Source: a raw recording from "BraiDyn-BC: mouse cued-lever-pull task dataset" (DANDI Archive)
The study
25 water-restricted, head-fixed mice were imaged over 15 sessions while learning to pull a lever with the right forelimb within 1 s of a tone and hold it for water. Rest and sensory stimulation under anaesthesia were also recorded.

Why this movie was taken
It is one recording of many, not chosen for what it shows: training day 12, female VGluT1-Cre::Ai162 mouse VG1-GC#125 (215 days; 38 of 63 trials rewarded). GCaMP6s in excitatory neurons reports population calcium, not single cells, through the intact skull. Olfactory bulbs are at top, visual cortex at bottom, left hemisphere on the left, though the picture may be rotated or mirrored. Left panel: blue-excited fluorescence, fixed contrast. Right: blue minus violet-excited dF/F (brighter = more active; -6.8% black to +34.4% white), relative to each pixel's 25th percentile in this clip; some blood-flow signal may remain on vessels. The clip has 199 frames, about 0.3 s apart (9 raw frames averaged), 0 to 59.4 s; no spatial scale. Tones (0.2 s) with successful pulls: 3.9 and 50.9 s; water: 4.0 and 51.7 s. Many other pull bouts, most with licks, occur between, e.g. 9.4-10.0, 12.9-14.6, 24.0-24.5, 34.8-35.8, 46.4-47.4 s.

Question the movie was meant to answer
How does activity across the dorsal cortex relate to movement and to behaviour during learning of the task?

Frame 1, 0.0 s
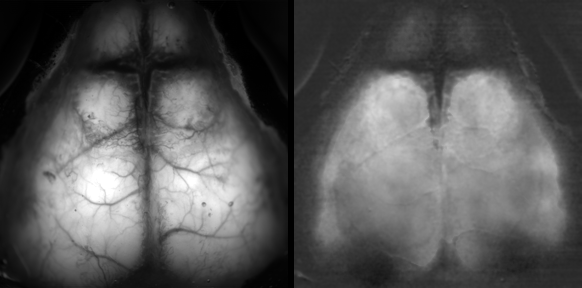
The system is the dorsal cortex of an awake mouse, where VGluT1 neurons, the main excitatory population, carry GCaMP6s. Spiking and synaptic input let calcium into their somata, dendrites and axons, so each patch of signal pools many cells, probably weighted toward the superficial layers. In other GCaMP6s mice the signal halves in about 0.4-0.5 s (PMC4177405), which smears quick events. Frontal motor areas help plan and drive forelimb and tongue movements, somatosensory areas receive the resulting touch and body feedback, and retrosplenial and visual cortex lie farther back. Callosal axons and shared arousal inputs couple the hemispheres. The experiment asks how these areas are engaged when a trained mouse hears a tone, pulls with the right forelimb (controlled mainly by the opposite, left motor cortex) and licks for water.

Nearly four seconds before the first listed tone, the cortex is already active because the mouse is pulling (0.0-0.4 s) and licking (0.0-0.2 s). Calcium is highest in both frontal motor regions, more than 20% above their low-activity baseline, intermediate over limb somatosensory and lateral cortex, and near baseline in posterolateral visual cortex and the olfactory bulbs. The near symmetry means a right-limb command alone cannot explain the pattern. Tongue movements, whole-body movement and arousal probably add to it, and one frame cannot separate them; residual blood-flow signal outlines some vessels.

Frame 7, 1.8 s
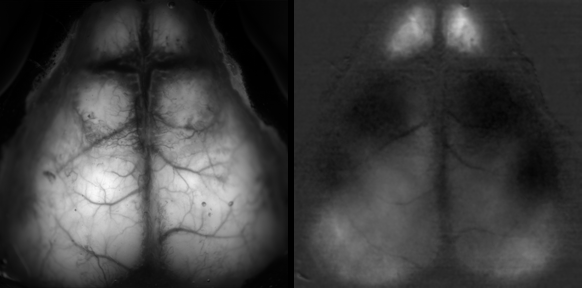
The frontal motor areas shut down as the pull bout ends at 0.4 s, while activity passes to other regions. Frontal calcium halves within 0.3 s and reaches baseline within 0.9 s, about as fast as GCaMP6s clears, so spiking there probably fell abruptly. By 1.2-1.8 s frontal and lateral, probably face-related, cortex drops to or below its baseline, further on the right. This could be reduced excitatory drive after movement, but delayed blood-volume increase may deepen it, since vessels now show as dark lines.

Central somatosensory cortex, probably limb and trunk areas, outlasts frontal cortex in both hemispheres, as lingering body feedback might. It persists longest on the left, still about 12% above baseline at 1.5 s when the right has fallen to 7%, as right-limb feedback would predict, though one event is weak evidence. Posterolateral visual cortex rises too, the right slightly before the left. The olfactory bulbs switch on between 0.6 and 1.2 s and stay high, probably through mitral and tufted cells driven by sniffing or odour. No tone is listed yet, so this reorganisation is not cue-evoked.

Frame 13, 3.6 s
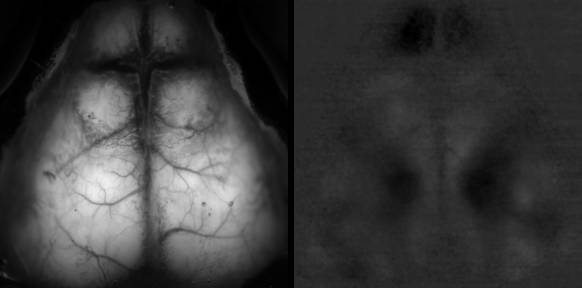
The dorsal cortex falls into a brief, widespread low-activity state just before the trial, then begins to leave it. Mitral and tufted cell drive probably ends soon after 2.1 s: the olfactory bulbs fade over about 0.6 s and are below baseline by 3.0 s, while visual cortex also subsides. Anterolateral frontal cortex rises modestly on both sides at 2.4 s, then wanes. Its recovery from the earlier trough within 0.6 s makes delayed blood volume a less likely main cause of that trough.

Somatosensory cortex then quiets, deepest at 3.3 s in both hemispheres, while midline cortex is spared. By 3.6 s most of it has rebounded, leaving a low pocket on each side in medial, probably trunk or parietal, cortex. So fast a rebound suggests renewed excitatory firing. The dip could be a synchronised lull of quiet wakefulness, or lost body feedback during stillness. The rebound precedes the 3.9 s tone, so it is spontaneous or anticipatory rather than cue-evoked.

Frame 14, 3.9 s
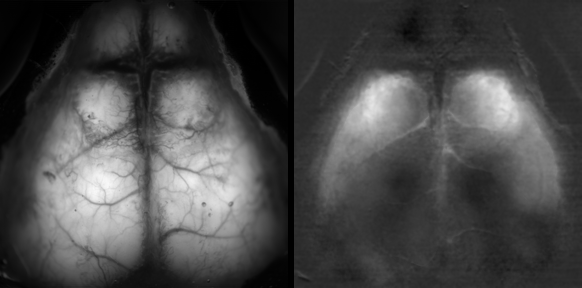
The frontal motor areas switch on abruptly in both hemispheres as the trial begins. From near baseline one frame earlier, calcium rises strongly in anterolateral frontal cortex and extends more weakly along the lateral, probably face and mouth, cortex. So steep a rise within about 0.3 s implies many excitatory neurons firing nearly together. Medial parietal or trunk cortex stays low and visual cortex barely changes, so this is not a global arousal wave.

The near symmetry does not single out the left-hemisphere command expected for a right-limb pull. Anterolateral frontal cortex is linked to lick planning in other mouse studies, so tongue and jaw preparation, bilateral movement planning and the pull itself probably overlap. The tone, pull and water at 4.0 s fall within about one averaged frame, so their contributions cannot be separated. Water came only about 0.1 s after the tone, so the pull may have started early, partly anticipatory. Bright vessel lines and embossed skull edges suggest slight brain motion, too small to explain the broad rise.

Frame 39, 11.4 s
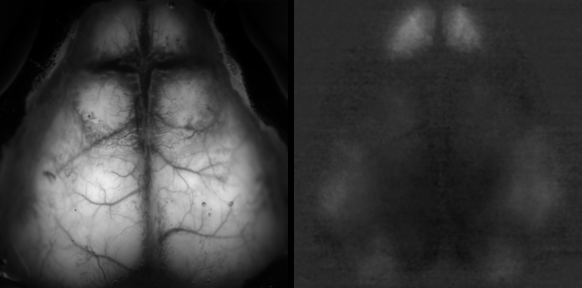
The cortex passes from the frontal command-like state into a body-feedback state that lasts as long as the pulling, then repeats a weaker version around an uncued pull. By 5.1 s frontal calcium has fallen near baseline while central, probably limb and trunk, somatosensory cortex is active in both hemispheres, somewhat more on the left. That fits sensory return from the right limb, but the bilateral response points to whole-body movement too. It holds at 13-16% while the mouse pulls and licks until about 6.4 s, with visual and lateral cortex engaged, and has largely faded by 7.8 s.

At 9.0 s, before the 9.4-10.0 s bout, anterolateral frontal cortex rises modestly while medial parietal or trunk cortex dips. As the bout begins at 9.3-9.6 s, frontal motor cortex reaches about 15% together with a midline band of medial frontal and retrosplenial cortex, and limb cortex follows at 9.9-10.2 s. Tone and water are therefore not required. Visual cortex is last, peaking at 10.8 s, and the whole cortex collapses by 11.4 s.

The olfactory bulbs are active at 5.1-8.1 s, wane around the bout and recover by 11.1 s. Their partly independent timing suggests sniff- or odour-linked drive.

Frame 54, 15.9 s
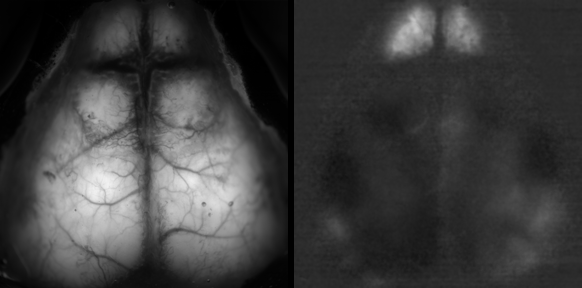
The cortex runs the lull, frontal drive and body-feedback sequence again without a listed tone or water, so it belongs to the animal's own action cycle. At 12.0 s, before the 12.9-14.6 s bout, somatosensory cortex falls well below baseline on both sides, while retrosplenial and medial frontal cortex stay slightly raised, as in the lull before the first trial. By 12.9 s frontal motor and lateral, probably face, cortex are active. Central, probably limb and trunk, cortex joins by 13.8 s and is still active at 14.4 s, when frontal calcium is already near baseline. Frontal firing therefore tracks starting movement more than sustaining it. The feedback is now somewhat stronger on the right, weakening the earlier case for right-limb input alone.

The olfactory bulbs go silent through 12.9-13.8 s, return by 14.4 s and stay strong. Earlier I called their timing partly independent; it now looks closer to alternation with bouts, probably through changed breathing or sniffing.

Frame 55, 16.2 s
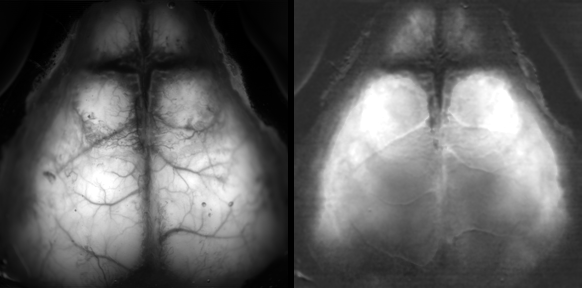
The frontal motor areas fire abruptly again in both hemispheres as the mouse starts another uncued pull, and lateral, probably face and mouth, cortex joins at once. At 15.9 s anterolateral frontal and lateral cortex lay near baseline. Within 0.3 s frontal calcium exceeds the +34% display limit, and a continuous lateral band rises to about 26%. Limb and trunk cortex rises to about 13% and posterior visual cortex hardly at all, so the surge is graded from front to back rather than uniform.

Such a jump implies near-synchronous excitatory firing. The blue-excited fluorescence itself rises by almost 40% in frontal cortex, while the violet-excited reference moves by only a few percent, so calcium makes nearly all of it. Licks begin at 16.3 s and the lever moves at 16.4-16.7 s with no listed tone or water, so this is a self-initiated action; the strong bilateral lateral component fits licking, and an arousal burst could contribute.

Olfactory bulb activity falls by nearly half in the same interval but stays above baseline, supporting a partial alternation with action. A shift from sniffing to action is a plausible cause.

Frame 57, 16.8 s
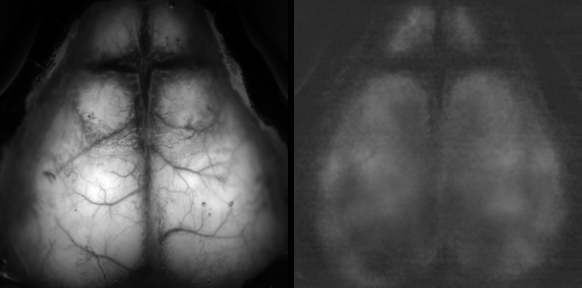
The frontal and lateral cortex end their surge soon after it began, so this was a brief burst matching a brief pull (16.4-16.7 s) rather than sustained drive. Anterolateral frontal calcium has lost about a third of its peak by 16.5 s and lies near 9% by 16.8 s, in both hemispheres. It halves in about 0.4 s, within the range reported for GCaMP6s in other mice (PMC4177405), so frontal firing probably stopped almost at once and the sensor then cleared. The same decay appears in the blue-excited fluorescence, so slight brain motion, seen as sharp vessel and skull edges, adds little.

Patches of somatosensory cortex now hold the strongest signal, at about 12% on both sides. They stand out because frontal cortex fell further, not because they rose. Limb cortex peaked with the frontal surge and has been falling since, so any body feedback was comparable in size to earlier bouts but much shorter, as a short action would produce. The olfactory bulbs remain low at 16.5-16.8 s, below half to two thirds of their level before the action.

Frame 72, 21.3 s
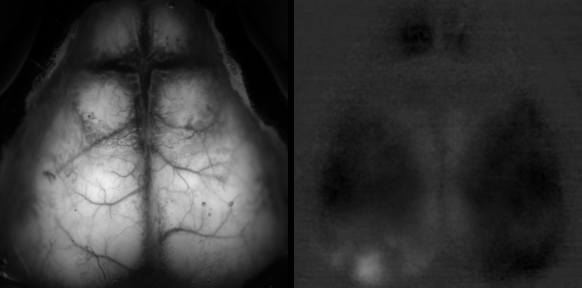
The cortex moves through short-lived local states and two further pulls, then re-enters the lull with somatosensory areas low and the midline spared. At 17.4 s, shortly after the pull, frontal and lateral cortex fall below baseline while a compact patch of left central, probably limb, somatosensory cortex stays active, as lingering right-limb feedback might. A focus in right visual cortex follows at 17.7 s. During the 18.6-19.1 s pull, frontal cortex rises only to about 7% and somatosensory cortex to about 10% by 19.5 s, when activity shifts to its posterolateral, perhaps whisker-related, part.

At 20.1 s the frontal motor areas surge within 0.3 s to about 25% on both sides, with one brief pull at the end of a long run of licks. Limb cortex stays near 5%, so body feedback does not always follow frontal drive, and the surge halves in about 0.3 s.

The olfactory bulbs are strongly active during this surge, which weakens their alternation with action; sniffing and action can probably overlap.

At 21.3 s a focus in left visual cortex is active while its right counterpart is low. Callosal and arousal coupling therefore do not force symmetry; lateralised visual input or spontaneous local firing could explain it.

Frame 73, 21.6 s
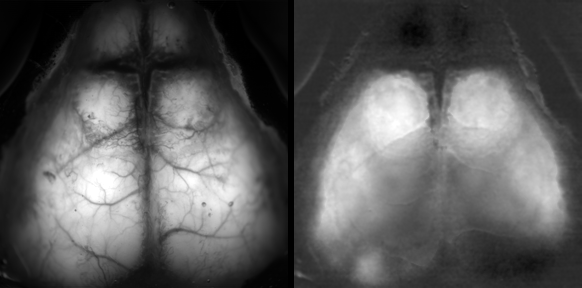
The frontal motor areas leave the lull in a single step, and lateral, probably face and mouth, cortex fires with them in both hemispheres. Calcium there climbs from at or below baseline to 25-29% within 0.3 s, while limb and trunk cortex rises to about half that. This closely repeats the 16.2 s surge, again with no listed tone or water but at a single brief pull (21.6 s), so it is a self-initiated action. No licks are recorded, so licking is not needed for the lateral component; other face movement, or a broad motor or arousal burst, could supply it. The blue-excited fluorescence rises by about as much and the violet-excited reference by only a few percent, so the event is mainly calcium despite sharp vessel and skull edges that signal slight brain motion.

The surge largely spares posterior cortex. The left visual focus persists and strengthens to about 12% while its right counterpart stays at or below baseline, so that local activity probably runs on its own drive. The olfactory bulbs also remain below baseline, unlike at 20.1 s, so their link to frontal activation varies from event to event.

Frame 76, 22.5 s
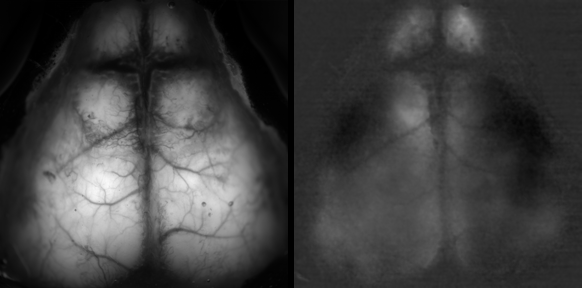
The frontal and lateral cortex drop out of their surge and leave a smaller, one-sided activity in left medial frontal cortex. Anterolateral calcium halves in about 0.4 s and is close to baseline by 22.2 s, again at a rate GCaMP6s can follow after firing stops, so the burst probably ended with the brief pull.

The left medial frontal patch, probably secondary motor cortex, stays at about 12% at 22.5 s, twice its right counterpart. It could reflect right-limb control lingering after the brief pull, or preparation, but the next pull is 1.5 s away, so the link is a guess. In other mice secondary motor cortex is among the areas that become less bilateral during task engagement (PMC6510533). Lateral frontal cortex sinks to or below baseline, further on the right; reduced firing or a delayed blood-volume rise could explain this.

Limb somatosensory cortex falls with the surge to about 4% by 22.2 s, so this action leaves little lasting body feedback. The left visual focus dissolves and right visual cortex returns to baseline. The olfactory bulbs switch on from 22.2 s, more strongly on the right, perhaps as sniffing resumes.

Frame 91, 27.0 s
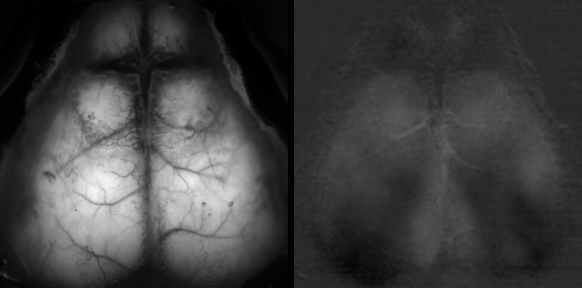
The cortex runs the lull, action and body-feedback sequence around the listed 24.0-24.5 s bout, then enters a new state led by retrosplenial cortex. At 23.1-23.4 s somatosensory and lateral cortex lie well below baseline on both sides, while right visual cortex is active. By 24.0 s frontal and somatosensory cortex have recovered together, only moderately, reaching about 10% in frontal cortex; the bright midline sinus and its tributaries are probably motion or blood signal. The surge with the single brief pull at 21.6 s was much larger, so frontal calcium does not simply scale with how long the lever is pulled.

At 24.6 s central, probably limb and trunk, somatosensory cortex dominates, more strongly on the right (about 14% against 10%). This again argues against feedback from the right limb alone, unless the picture is mirrored. It mostly fades by 25.5 s as the olfactory bulbs switch on.

By 26.4 s, between pulls, retrosplenial cortex is active in both hemispheres, sharply bounded while its neighbours stay low. Shared input, perhaps thalamic or hippocampal, could drive such a state. It weakens by 27.0 s as frontal and lateral cortex rise modestly on both sides.

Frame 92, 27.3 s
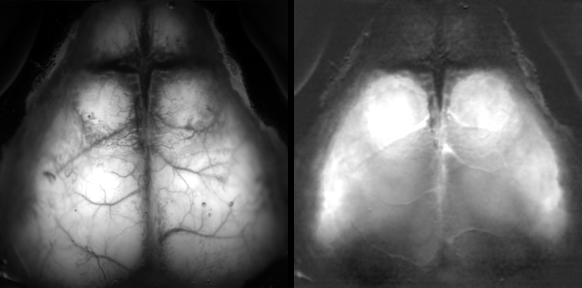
The frontal motor areas and lateral, probably face and mouth, cortex surge together in both hemispheres as the mouse begins another uncued pull, ending the retrosplenial-led state. The modest frontal rise at 27.0 s jumps within 0.3 s past the display limit, and lateral cortex reaches about 30%. Limb and trunk cortex rises to about 20%, so retrosplenial cortex no longer stands out, while posterior visual cortex and the olfactory bulbs stay near baseline.

This repeats the front-to-back gradient of 16.2 and 21.6 s. Licks and lever movement both start at 27.4 s, inside this averaged frame, with no listed tone or water, so it is a self-initiated pull and lick. The left frontal side is only slightly stronger, a weak hint of the right-forelimb control expected there.

Synchronous firing probably supplies nearly all of the peak. The blue-excited fluorescence itself brightens by about 38% in frontal cortex, while the violet-excited reference does not fall, so a reference drop cannot create it. Vessel and skull edges sharpen with slight brain motion, which is too small to explain so broad a rise.

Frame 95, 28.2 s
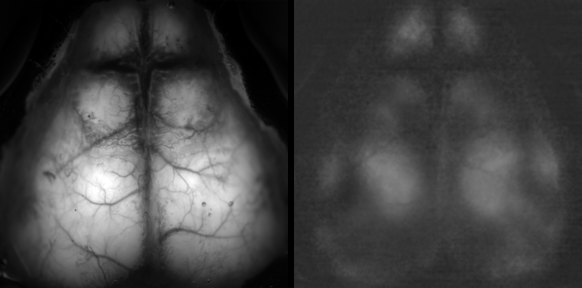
The cortex hands over from the frontal and lateral surge to a body-feedback state, with central, probably limb and trunk, somatosensory cortex now leading in both hemispheres. Frontal calcium halves in about 0.45 s and is close to baseline by 28.2 s, while the limb patches fall only from about 20% to 12%. They stand out partly because their neighbours fall, but holding above 11% for 0.9 s suggests continued excitatory firing during and after the 27.4-27.8 s pull. A smaller lateral patch, probably face or mouth cortex, also persists, a little more strongly on the right; the cortex between it and the limb patch drops to or below baseline on the left.

This clear, bilateral sequel differs from the brief ones after 16.2 and 21.6 s. The 16.4-16.7 s pull was almost as long, so pull duration alone does not set its size; this action perhaps involved the limbs or trunk more, or the lever more forcefully.

The olfactory bulbs rise only weakly during the surge and climb again from 28.2 s as frontal activity ends, perhaps with resumed sniffing.

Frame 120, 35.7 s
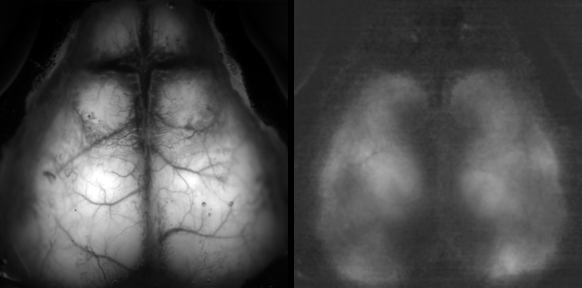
The cortex passes through several network states and a short uncued pull, then engages broadly during the listed 34.8-35.8 s bout. At 29.1 s frontal and anterolateral cortex switch on to about 11% on both sides with no recorded pull or lick, and by 29.4 s posterior cortex lies below baseline. By 30.6 s retrosplenial cortex joins frontal cortex along the midline, with somatosensory cortex a low pocket on each side. This state comes 0.6 s before a pull with licks at 31.2-31.8 s, when frontal cortex is near 9%, and bilateral limb and lateral activity follows by 31.8-32.1 s. The midline state may therefore accompany preparation.

Most of the cortex is near baseline by 33.3 s, and somatosensory cortex is well below it at 34.2 s. With the next bout, limb and trunk cortex reaches 13-17% by 35.1 s, briefly stronger on the right, and by 35.7 s limb, lateral face and right visual cortex are active, as bilateral body feedback would predict. Frontal cortex also remains raised late in the bout, weakening my claim that it mainly tracks movement onset.

The olfactory bulbs are active with frontal cortex at 29.4 s but silent from 30 s through the 31.2-31.8 s pull, and return at 32.4-32.7 s.

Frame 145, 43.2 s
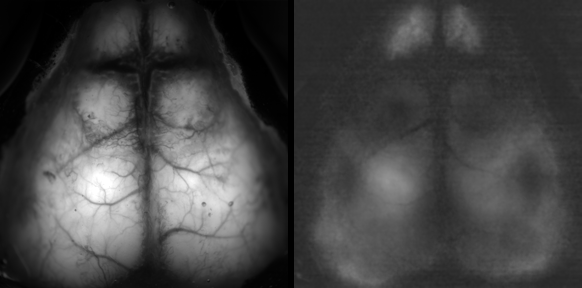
The cortex swings between near-silence and action twice, ending with activity focused in left central, probably limb, somatosensory cortex. After the bout most areas fall to or below baseline by 36.9 s. Visual cortex sinks furthest on both sides, through reduced firing or a delayed blood-volume rise, and recovers by 38.1 s. An uncued pull with licks at 38.9-39.7 s brings frontal cortex to about 15%, then lateral and limb cortex to about 12% by 39.6 s; all quiet by 40.8 s.

At 42.0 s medial frontal and retrosplenial cortex lead, with somatosensory cortex lower on each side, as at 30.6 s, and by 42.3 s most of the cortex joins; bright vessels suggest motion adds to the signal. Pulling begins at 42.2 s, so this state again sits at the start of an action. Limb cortex holds 12-15% during the 42.2-43.2 s pull, and by 43.2 s the left clearly exceeds the right (about 14% against 9%), as feedback from the right limb would predict. The left visual focus also recurs at 42.0 s while its right counterpart is low.

The olfactory bulbs are active at 36.9, 40.8 and 43.2 s, when frontal cortex is low, but also fall silent at 38.1 s without frontal activation, so frontal drive alone cannot explain their pauses.

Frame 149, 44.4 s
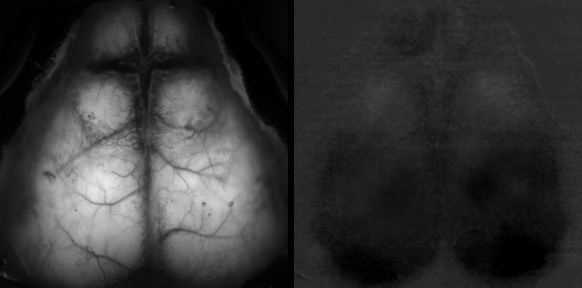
The cortex shuts down its body-feedback state as the pull ends (43.2 s) and enters a posterior low. Retrosplenial and neighbouring medial cortex quiet first, by 43.5 s. The left limb patch fades step by step and is lost by 44.1 s, outlasting its right counterpart. It roughly halves with each averaged frame, about as fast as frontal calcium fell after the surges at 16.2 and 27.3 s, so both declines are compatible with firing stopping and GCaMP6s clearing.

Visual cortex then falls well below baseline on both sides, and a low pocket forms in right somatosensory cortex. Withdrawn excitatory drive probably contributes, but a delayed blood-volume rise could deepen the trough, as at 36.9 s.

By 44.4 s anterolateral frontal cortex lies 1-2% above baseline in both hemispheres, standing out only because the rest is low. It resembles the start of earlier pre-action patterns, but the next pull is 2 s away, so preparation is only a guess. The olfactory bulbs fade from 43.8 s and are silent by 44.4 s, perhaps as sniffing pauses.

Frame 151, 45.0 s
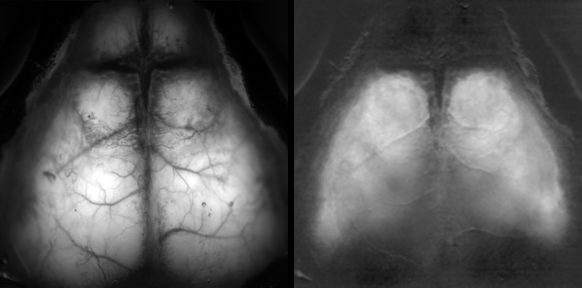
The frontal motor areas and lateral, probably face and mouth, cortex surge again in both hemispheres, from the faint anterolateral frontal activity at 44.4 s. Most of the rise comes by 44.7 s and calcium climbs further, to about 25%, by 45.0 s, so the drive is renewed or sustained for at least two averaged frames. The lateral band reaches far back on both sides, into cortex that is perhaps whisker or auditory. Limb cortex rises to about 13%, retrosplenial cortex only slightly; visual cortex stays at or below baseline and the olfactory bulbs remain silent.

Unlike the surges at 16.2, 20.1, 21.6 and 27.3 s, this one has no recorded pull, lick, tone or water, the next lick and pull are more than a second away, and body movement is low. A large frontal-lateral event therefore does not require a pull. Unmeasured face or whisker movement, an aborted action or a spontaneous synchronous event could explain it. The blue-excited fluorescence rises by about 26% while the violet-excited reference hardly moves, so the surge is a calcium event, although sharp vessel edges suggest slight brain motion.

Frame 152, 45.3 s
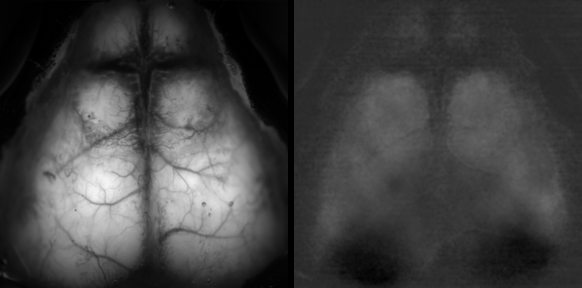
The frontal motor areas and lateral, probably face and mouth, cortex drop out of the surge, falling from about 25% to 8% within one averaged frame on both sides. The blue-excited fluorescence falls by the same amount while the violet-excited reference changes by only 2-3%, and limb cortex falls just as steeply. The excitatory firing behind the surge therefore probably stopped across the whole network at once. This is quicker than average GCaMP6s decay in other mice (about 0.4-0.5 s to half, PMC4177405), though within its spread; a small blood-volume rise may add to it.

Visual cortex slips back below baseline on both sides. Its partial recovery at 45.0 s was probably weak shared input or light scattered from active neighbours rather than an offset common to the map, since the olfactory bulbs did not rise then.

Posterolateral cortex, perhaps whisker or auditory, keeps only about 3-4% on each side. Limb and trunk cortex shows no body-feedback phase, which fits the absence of any recorded pull. The olfactory bulbs recover faintly, perhaps as sniffing resumes.

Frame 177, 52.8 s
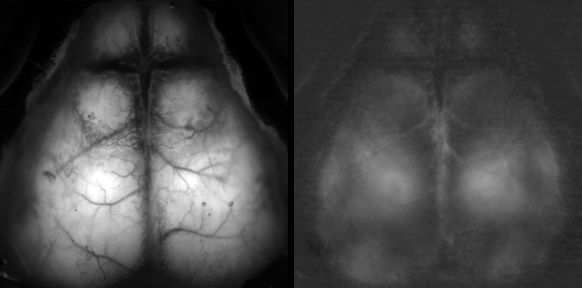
The cortex completes two cycles ending in body feedback, one around the listed 46.4-47.4 s bout and one around the rewarded trial. The posterior low lifts by 46.5 s, and by 47.4-47.7 s limb and trunk somatosensory cortex is strongly active in both hemispheres, lasting almost 1 s beyond the bout. The olfactory bulbs peak after the bout, at 48.6 s, and by 49.2 s the cortex is nearly silent apart from a left posterolateral patch.

At 50.4-50.7 s, before or just reaching the 50.9 s tone, frontal, retrosplenial and visual cortex surge to about 20%, with somatosensory cortex lower and the bulbs silenced. No pull or lick is recorded and body movement is low, so an arousal or preparatory shift is plausible. It differs from the lull before the first trial, so pre-trial state is not fixed.

After the tone the surge collapses instead of growing: by 51.3 s most cortex is at or below baseline, so no clear tone response appears in these areas. The midline vessels brighten from 51.6 s, probably motion or blood signal linked to pulling and licking, which start at 51.7 s with the water. Limb and trunk cortex reaches about 14% by 52.2 s and leads bilaterally at 52.8 s, with moderate lateral activity, fitting whole-body and perhaps licking feedback.

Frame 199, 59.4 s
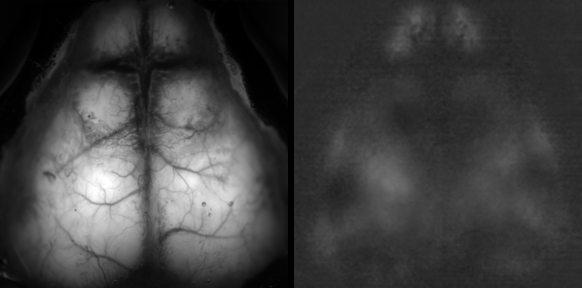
The cortex leaves post-reward body feedback, makes one uncued pull, falls nearly silent, and then passes through a visual-led state into another pull. At 54.0 s limb and trunk somatosensory cortex stays strong on both sides after pulling has stopped and the midline vessel signal has gone, so its activity is probably neuronal. By 54.9-55.2 s it is fading and visual cortex lies below baseline. A pull with licks at 55.3-56.1 s reactivates frontal and limb cortex to about 10%, lateral cortex only weakly, with the olfactory bulbs still active, so sniffing and action need not exclude each other.

At 57.3 s most cortex is below baseline except for a focus in each visual cortex, stronger on the right. By 58.2 s visual cortex reaches about 20% bilaterally, with retrosplenial cortex moderately raised, medial frontal cortex slightly raised and somatosensory cortex near baseline. Visual input, eye movement or arousal could drive this; no stimulus is listed. The next lick and pull begin at 58.4 s, and by 58.5 s the lead has passed to frontal cortex, at about 13%, while visual activity halves. Limb somatosensory cortex follows at 59.1-59.4 s, led by the left, as the bulbs recover.

